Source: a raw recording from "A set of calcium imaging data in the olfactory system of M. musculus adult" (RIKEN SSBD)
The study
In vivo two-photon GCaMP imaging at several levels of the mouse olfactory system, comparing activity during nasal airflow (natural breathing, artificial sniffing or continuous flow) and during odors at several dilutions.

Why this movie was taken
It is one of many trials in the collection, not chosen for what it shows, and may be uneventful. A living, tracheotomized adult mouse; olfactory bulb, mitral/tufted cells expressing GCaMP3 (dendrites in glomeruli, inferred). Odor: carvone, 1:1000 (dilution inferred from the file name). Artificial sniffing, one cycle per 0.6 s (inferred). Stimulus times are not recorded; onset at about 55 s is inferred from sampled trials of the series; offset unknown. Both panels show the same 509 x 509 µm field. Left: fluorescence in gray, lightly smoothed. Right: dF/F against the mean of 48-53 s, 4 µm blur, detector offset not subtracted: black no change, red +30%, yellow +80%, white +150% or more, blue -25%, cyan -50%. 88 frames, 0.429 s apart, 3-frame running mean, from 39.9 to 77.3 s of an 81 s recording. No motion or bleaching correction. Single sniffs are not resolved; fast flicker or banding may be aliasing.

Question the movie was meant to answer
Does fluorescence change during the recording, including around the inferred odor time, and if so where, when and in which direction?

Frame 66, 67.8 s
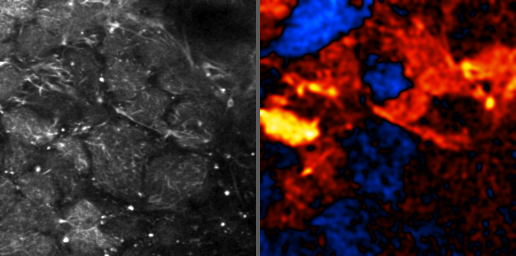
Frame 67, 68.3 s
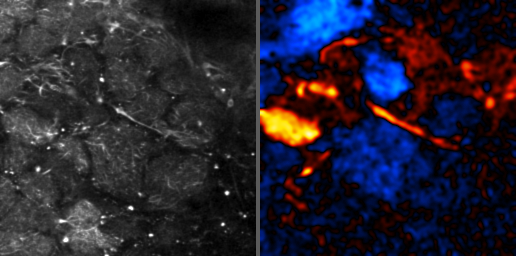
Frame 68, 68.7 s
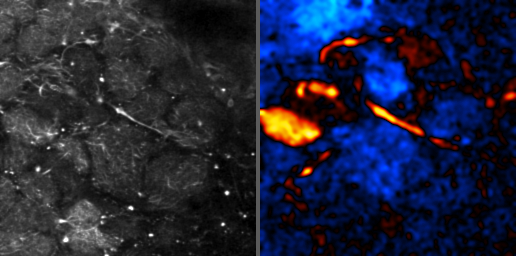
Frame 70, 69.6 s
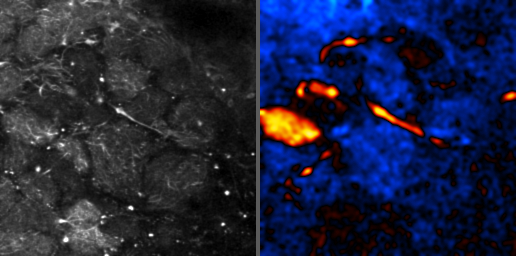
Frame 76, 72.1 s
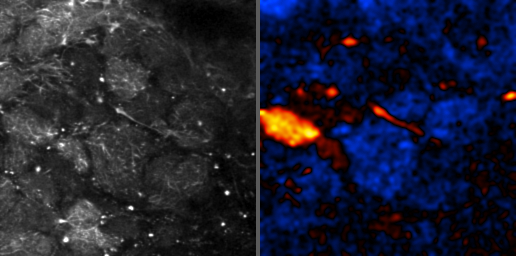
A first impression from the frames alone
One glomerulus outlasts the shared collapse by more than 9 s, with fixed borders and slow decline. Seen: it stays near 84% at 67.8 s, about 60% near 72 s and about 40% at 77.3 s, while other strong responders reach baseline within about a second. Its outline stays sharp, and a small hot spot at its pointed end remains brightest around 75-76 s. Established: GCaMP3-type sensors lose signal much faster than this (PMC4630588), and some glomeruli show slowly recovering glutamate input (PMC8059884). Inference: residual carvone at a sensitive receptor, slow receptor deactivation, or self-sustained firing among sister tufted cells could hold it up. Either could leave a glomerulus-specific trace of a recent odor. It was also seen in the two other carvone trials.

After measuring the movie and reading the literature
One smell-map unit stays active after odor ends
When the carvone response collapses across a mouse's olfactory bulb, one cluster of dendrites keeps about half of its late-odor signal for the remaining 9-10 seconds of film, in three of three trials of one field, and the film cannot tell whether lingering odor or the nervous system causes it.

The cause of this tail could not be tested: no movie shows receptor axons, glutamate, another dilution or a drug block. What follows is a confirmed observation with an open explanation.

During carvone most regions of this field brighten for about 12 s and collapse together. One glomerulus at the left edge does not. It loses about 30% of its late-odor signal in step with the collapse, then fades slowly, and at the end of the film it still holds 47%, 46% and 47% of the late-odor level in trials 7, 8 and 9. It reaches half at about 75-76 s; other responders do so at 67.5-68.0 s. The tail occurs in 3 of 3 trials here and in 0 of 18 other segmented responding regions, including 4 whose peaks are at least as large.

Could processing have made it? A 3-frame running mean smears about one second, not nine, and would affect every region. Movement, clipping, display black level and spill-over were checked and do not explain it. The excerpt stops at 77.3 s of 81 s, so the end of the tail is not seen, and the fitted time constants of 15-22 s are extrapolations.

Measurements against the first reading: the pointed-end hot spot declines rather than peaking at 75-76 s. A small patch cut by the right edge also persists in 3 of 3 trials, and thin processes and a faint neighbour outlast the odor, so 'one glomerulus' means one of the sizeable regions counted. I had also taken its slightly late rise as a special feature; 2 of 18 other regions rise later without a tail, so I drop that. It does adapt least: none of the 18 adapts less in all trials.

The tail covers the whole glomerulus in nearly the odor-period pattern (r about 0.91) and stops at its border. That fits shared input: residual carvone at one receptor, or receptor neurons slow to switch off. I give this about 55%. Self-sustained firing or slow calcium in sister dendrites, about 35%, would look much the same; accessory-bulb mitral tufts show such a two-phase decay. Indicator kinetics are unlikely.

The nearest opened paper, PMC8059884, already describes glutamate input to some glomeruli that returns slowly after odor offset, with matching M/T calcium. What is left is one more, unusually clean case: one field, one odor, one dilution. Whether it is specific to carvone is untested. The source paper could not be found or opened, and neither could the odor afterimage paper.

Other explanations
1. Self-sustained firing or slow calcium/sodium handling in the M/T dendrites or glomerular circuit (about 35%). For: persistent discharge of main-bulb mitral cells (Matsumoto 2009, title seen); accessory-bulb mitral tufts show a fast (1.9 s) then very slow (47 s) calcium decay (PMC4684409); the repeatable fine structure of the ratio map. Against: 0 of 18 other regions show it, including 4 with peaks at least as large in all three trials, so it is not a general M/T property set by response size; few mitral signals outlasted stimulation of a single glomerulus (PMC6175855).
2. Rebound or release from inhibition after offset (about 5%). Against: no second rise in the left glomerulus.
3. Indicator kinetics or saturation (about 3%). Against: GCaMP3 decays in about 0.2-1 s (PMC4630588) and equally bright regions collapse. 
4. Drift, bleaching, spill-over, display or averaging artefact (about 2%). A 3-frame mean can smear about 1 s, not 9 s, and would act on all regions; motion, ring and clipping checks were negative.

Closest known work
NEAREST OPENED: PMC8059884: glomerular glutamate onto M/T dendrites, with prolonged increases returning slowly to baseline after odor offset in some glomeruli and close M/T calcium correlation. Same kind of event; differs in sensor, odors and 2-8 s pulses, and the passages read give no decay time. Left as new: only this carvone case, its 9-10 s duration, its two-phase shape, and 3 of 3 trials against 0 of 18 neighbours.
PMC3761593 (Patterson 2013, odor afterimage; not openable; title seen): nearest in concept.
Matsumoto 2009, persistent discharge of mitral cells (title only).
PMC4684409 (opened): accessory-bulb mitral tuft calcium, 1.9 s and 47 s decay phases; different bulb, spike trains evoked through a patch pipette.
PMC6175855 (opened): stimulation of one glomerulus; few mitral but many interneuron signals outlast it by seconds.
PMC4219419 (opened): 15 s odors; tufted cells adapt fast, some mitral cells rise and decay slowly.
PMC8474650 (opened): diverse M/T glomerular output including off responses; no long tail in the passages read.
PMC4630588 (opened): GCaMP3 speed.
PMC3610170, PMC6768483, PMC9352350, PMC3578271, PMC4585128, PMC5951802 (opened): no matching tail in the passages read.

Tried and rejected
Drift: at most 0.25 px within a trial, 0.45 px between trials. Saturation: at most 0.06% of pixels. Spill-over: ring at baseline. Black-level effect: avoided with absolute dF ratios. Response size as cause: 4 of 18 other regions have peaks at least as large in all trials and no tail. Late rise as a linked property: dropped, 2 of 18 others rise later without a tail. A few dendrites as sole source: tail is glomerulus-wide (5-95% of pixel tail/odor ratios about 0.3-0.6), though with repeatable fine structure. Late-growing hot spot: rejected, it declines. Carry-over from an earlier trial: ROI F0 0.131, 0.128, 0.124 does not climb (order and interval inferred); a small positive pre-odor slope of 0.003 dF/F per frame or second-scale unit in trials 7 and 8, near zero in 9, is far too small. Strict uniqueness: narrowed, because the right-edge patch persists too. Exponential versus linear decay: not decidable in 7 s.

